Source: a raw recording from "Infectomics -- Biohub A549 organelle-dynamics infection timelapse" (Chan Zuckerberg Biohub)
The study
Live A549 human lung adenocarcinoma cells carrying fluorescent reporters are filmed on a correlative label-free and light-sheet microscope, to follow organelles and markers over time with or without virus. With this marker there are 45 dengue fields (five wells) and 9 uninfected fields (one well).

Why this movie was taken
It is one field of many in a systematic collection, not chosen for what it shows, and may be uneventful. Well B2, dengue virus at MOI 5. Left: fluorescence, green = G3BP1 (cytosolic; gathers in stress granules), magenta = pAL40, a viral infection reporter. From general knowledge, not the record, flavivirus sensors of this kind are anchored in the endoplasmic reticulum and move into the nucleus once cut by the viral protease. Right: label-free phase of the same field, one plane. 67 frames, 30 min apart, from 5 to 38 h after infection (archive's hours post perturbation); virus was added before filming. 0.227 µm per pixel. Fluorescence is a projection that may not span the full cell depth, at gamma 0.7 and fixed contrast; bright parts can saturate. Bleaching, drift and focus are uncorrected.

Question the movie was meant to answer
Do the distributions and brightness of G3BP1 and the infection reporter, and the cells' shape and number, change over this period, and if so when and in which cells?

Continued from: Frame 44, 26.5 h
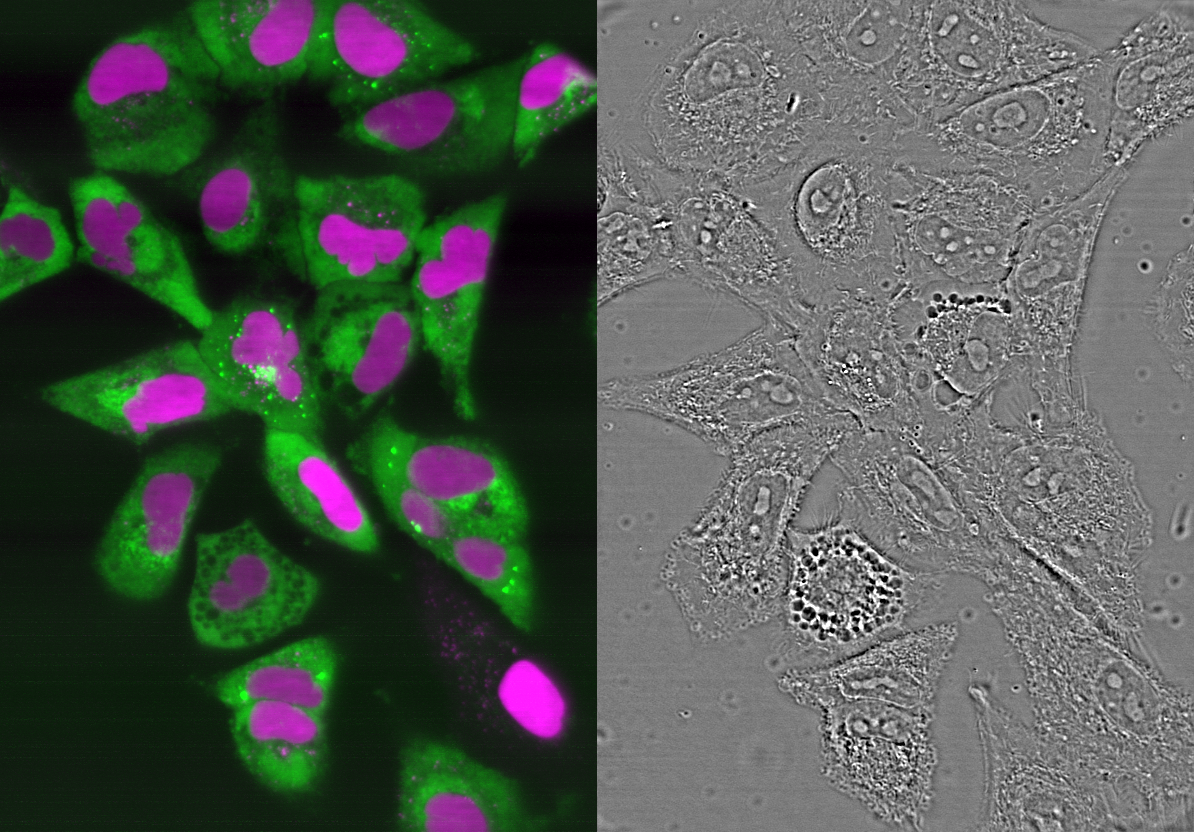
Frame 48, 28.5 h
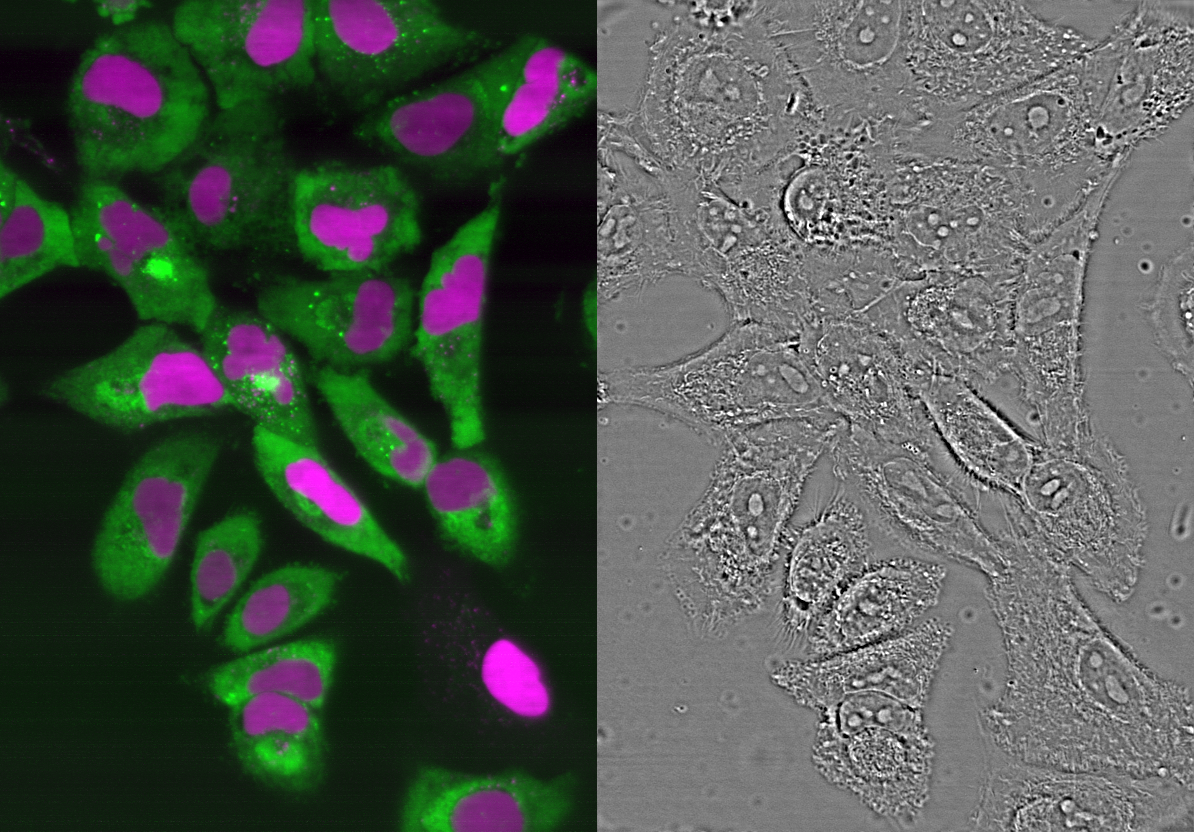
The heavily vacuolated cell divides, so vacuolation and nuclear pAL40 still allow mitosis. At 27.0 h it is rounded, with pAL40 mixed through the cytoplasm and vacuoles at its rim; two daughters appear at 27.5 h and have spread by 28.0 h, with pAL40-filled nuclei and no large vacuoles. Vesicle fusion with the plasma membrane or shrinkage could clear them this quickly. The lower cell of the isolated pair also forms vacuoles and largely loses them by 28.5 h, while a small upper cell with an oval nucleus is gaining them.

A left-side cell with a lobed nucleus builds a bright juxtanuclear G3BP1 body from 28.0 h, plus scattered foci. Its compactness resembles the puncta-rich daughter's cluster, so coalescing stress granules or an aggregate are possible.

The group with three nuclear bodies resolves into two cells: the foci-bearing binucleate cell contracts and slides off a smoother, large-nucleus neighbour that had crept over it. The discrete foci go with the binucleate cell, so its condensation has lasted, with changing size and number, since 18.5 h.

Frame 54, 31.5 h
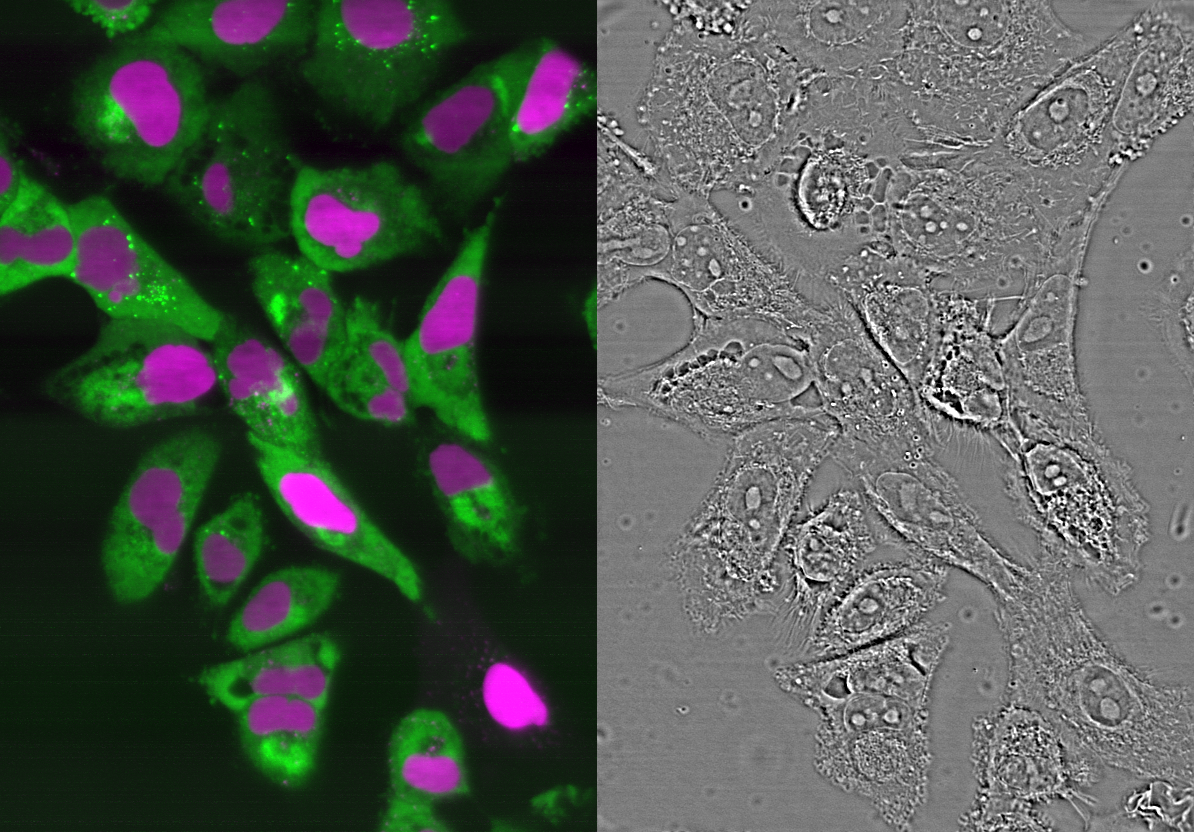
G3BP1 now collects beside the nucleus in more cells, while the body I flagged earlier proves reversible. The left-side cell's bright juxtanuclear mass breaks into small spots by 29.0 h, and these become many discrete foci by 30.5–31.5 h, so it was not a fixed aggregate. The central oval-nucleus cell, vacuolated earlier, gains a crescent from 29.0 h that condenses into a bright body, its nucleus curving around it; the upper-left cell brightens similarly from 29.5 h. Condensation near viral RNA-rich ER is a guess; local thickening could contribute.

The cell at the lower edge rounds by 30.0 h, mixing pAL40 with G3BP1, and divides by 30.5 h; a daughter has a pAL40-filled nucleus by 31.0 h. The cell with two nuclear bodies also rounds at 31.0 h but keeps both bodies, so that is contraction, not mitosis; by 31.5 h it is angular but still compact, and vacuoles are opening inside it.

Vacuolation still comes and goes: the left cell with the intense nucleus peaks near 30.0–30.5 h and is mostly cleared by 31.5 h, while the right-hand round-nucleus cell stays vacuolated.

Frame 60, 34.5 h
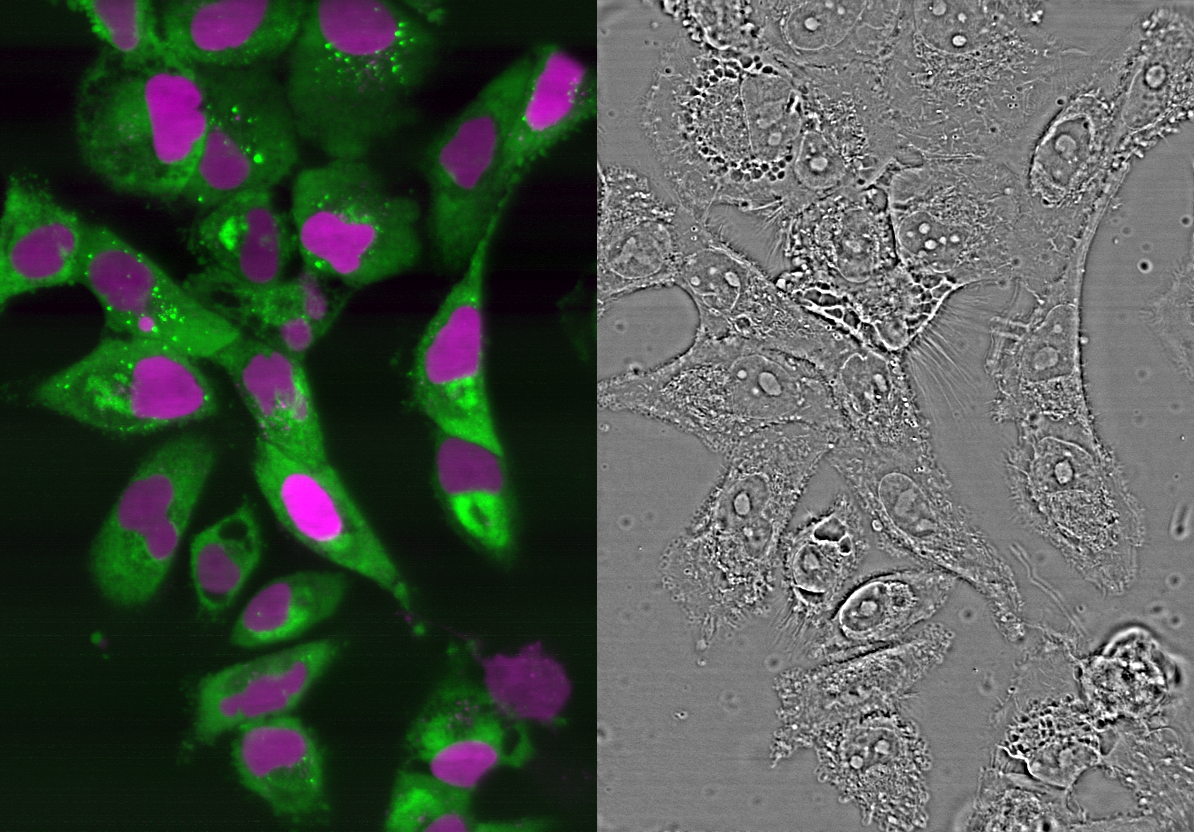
The pAL40-only cell dies, probably by apoptosis. Still spread at 31.5 h, it has retracted by 32.0 h into a blebbing, highly refractile body with a shrunken, intensely bright nucleus. By 32.5 h pAL40 is dim and spread through the rounded remnant, as expected if the nuclear barrier fails and reporter leaks. No daughters appear by 34.5 h, arguing against mitosis. Prolonged strong nuclear pAL40 makes dengue a plausible cause, but equally bright neighbours survive.

Contraction alone is not fatal: the compact, refractile upper cell with a narrow nucleus respreads by 34.0 h, its nucleus broader. The cell with two nuclear bodies crawls back to the central group and stretches thin around large vacuoles.

Vacuolation largely clears from the right-hand round-nucleus cell by 33.0 h, then rings the upper-left cell's nucleus by 34.5 h as its juxtanuclear G3BP1 disperses. On the right, two neighbours gather G3BP1 around a dark juxtanuclear centre, possibly excluded by Golgi or a centrosomal membrane cluster. The lobed-nucleus cell on the left keeps its foci.

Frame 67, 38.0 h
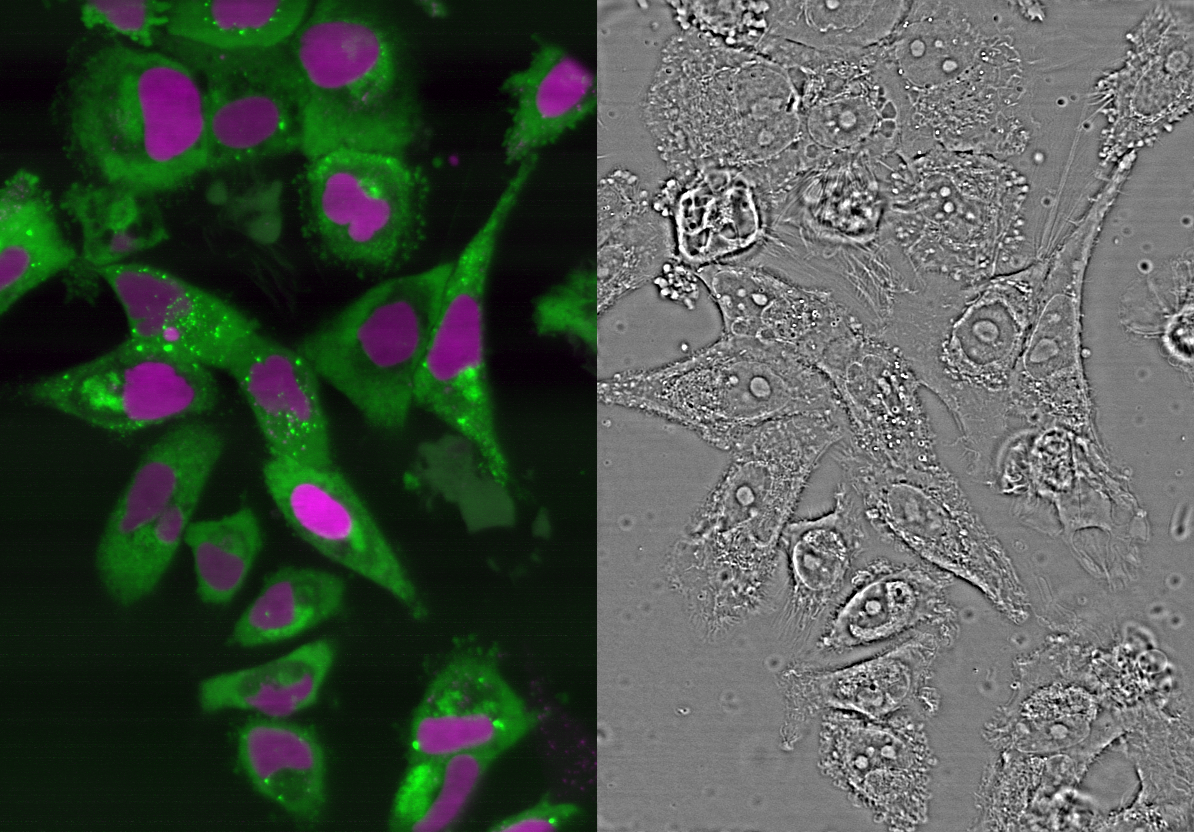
Cell death accelerates, now ending in loss of membrane integrity. The lower of the two right-hand neighbours is still spread at 35.5 h; by 36.0 h it is a rounded body, its nuclear pAL40 lost and G3BP1 faint and even throughout. It balloons into a smooth blister by 37.0–37.5 h and collapses by 38.0 h. The central oval-nucleus cell contracts by 36.0 h, blebs at 36.5 h and is a similar ghost by 37.0 h. Soluble protein probably leaked through a ruptured membrane, as in lytic death or late apoptosis. The dead pAL40-only cell loses its remaining reporter by 36.0 h, probably secondary necrosis. Both new victims had juxtanuclear G3BP1 and only moderate nuclear pAL40; brighter neighbours survive, so neither marker alone predicts death.

The vacuolated cell with two nuclear bodies shrinks into a refractile, blebbing body; having recovered before, its fate is open, as is that of a right-edge cell that rounds at 35.5 h and does not respread. The upper-left cell's vacuoles clear by 38.0 h.

G3BP1 condensation stays dynamic: the puncta-rich cell's daughter turns its juxtanuclear cluster into discrete foci from 35.0 h, while the left lobed-nucleus cell's foci cluster at 37.0–37.5 h and disperse again.

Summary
These A549 cells report two processes on different schedules: probable cleavage of pAL40 by viral protease, and G3BP1 condensation. At 5 h, pAL40 is mostly a diffuse cytoplasmic haze with bright juxtanuclear puncta, and G3BP1 is smooth. Nuclear pAL40 edges up from 8–9 h, is clear by 10.5 h and fills nearly all nuclei by 18 h, when nuclei are about seven times brighter than the cytoplasm. The haze thins as nuclei fill, most plainly in the central and pAL40-only cells (12.0–15.0 h), which fits release from the ER and import better than expression alone. The cells keep dividing, with nuclear reporter dispersing at mitosis and returning within about 30 min; the last division I saw was near 30.5 h.

G3BP1 first condenses in one cell at 13.0 h and clears there by 18.0 h. Others follow from 18.0 h, condensing, dissolving and re-forming out of step, as stress granules do when translation stalls and recovers. Reversible vacuolation appears from 22 h. The first clear death is at 24.0 h, the pAL40-only cell follows at 32 h, and two more cells leak their soluble protein at 36–38 h, while many pAL40-positive neighbours survive.

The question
Yes, both reporters and the cells change. In two uninfected fields nuclei stay darker than cytoplasm to 38 h, G3BP1 stays smooth and no packed vacuoles form, and a dengue field from another well repeats the nuclear shift, foci, vacuoles and deaths. The nuclear shift is therefore very probably due to infection, and the foci and vacuoles probably are, though all controls come from one well. A death also occurs in an uninfected field, so single deaths cannot be assigned. Nuclear pAL40 rises in nearly all cells (compare 5.0, 13.5 and 18.0 h), early in the puncta-rich and long lower cells and later in the large central and pAL40-only cells. Many nuclei are dimmer at 38 h but still well above their cytoplasm; bleaching or reporter loss could explain this. G3BP1 becomes focal in a minority: the long lower cell (13.0–17.0 h), the puncta-rich cell's daughter (18.0 and 38.0 h), the binucleate cell (from 18.5 h), the spindle-shaped cell (24.5 h, clearing by 25.0 h) and the left lobed-nucleus cell (38.0 h). Cells in view rise from roughly 15 to about 20 through division and migration, despite late rounding, blebbing and death.

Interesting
1. G3BP1 foci cycle, with one cell clearing most of them in 30 min. In dengue-infected liver cells granules are suppressed or only sporadic, and eIF2α phosphorylation stays basal [PMC5225315], so visible cycles here are notable. I am fairly confident of the cycling, not the cause. Test with PKR knockout, puromycin labelling, and eIF3B and dsRNA staining, since some juxtanuclear bodies could be other aggregates.

2. Large vacuoles come and go, and one heavily vacuolated cell divided at 27.0–27.5 h. ER-derived vacuoles have been linked to paraptosis-like death in Zika infection [PMC9555206], yet most here resolve, so swollen endosomes or macropinosomes are as likely. The reversibility is clear, the membrane's identity unknown. Test with dextran uptake, LAMP1 and ER markers.

3. pAL40 puncta, prominent at 5.0 h, are sparse by 38.0 h; in the pAL40-only cell they fade between 14 and 25 h while its nucleus stays intense. Puncta also become sparser in uninfected fields, though there they keep half or more of their share of the signal, whereas here it falls about tenfold. Turnover, dilution or bleaching therefore explains part of the loss, and release to the nucleus may explain the rest. Test with photoconversion, a protease inhibitor and an uncleavable reporter.

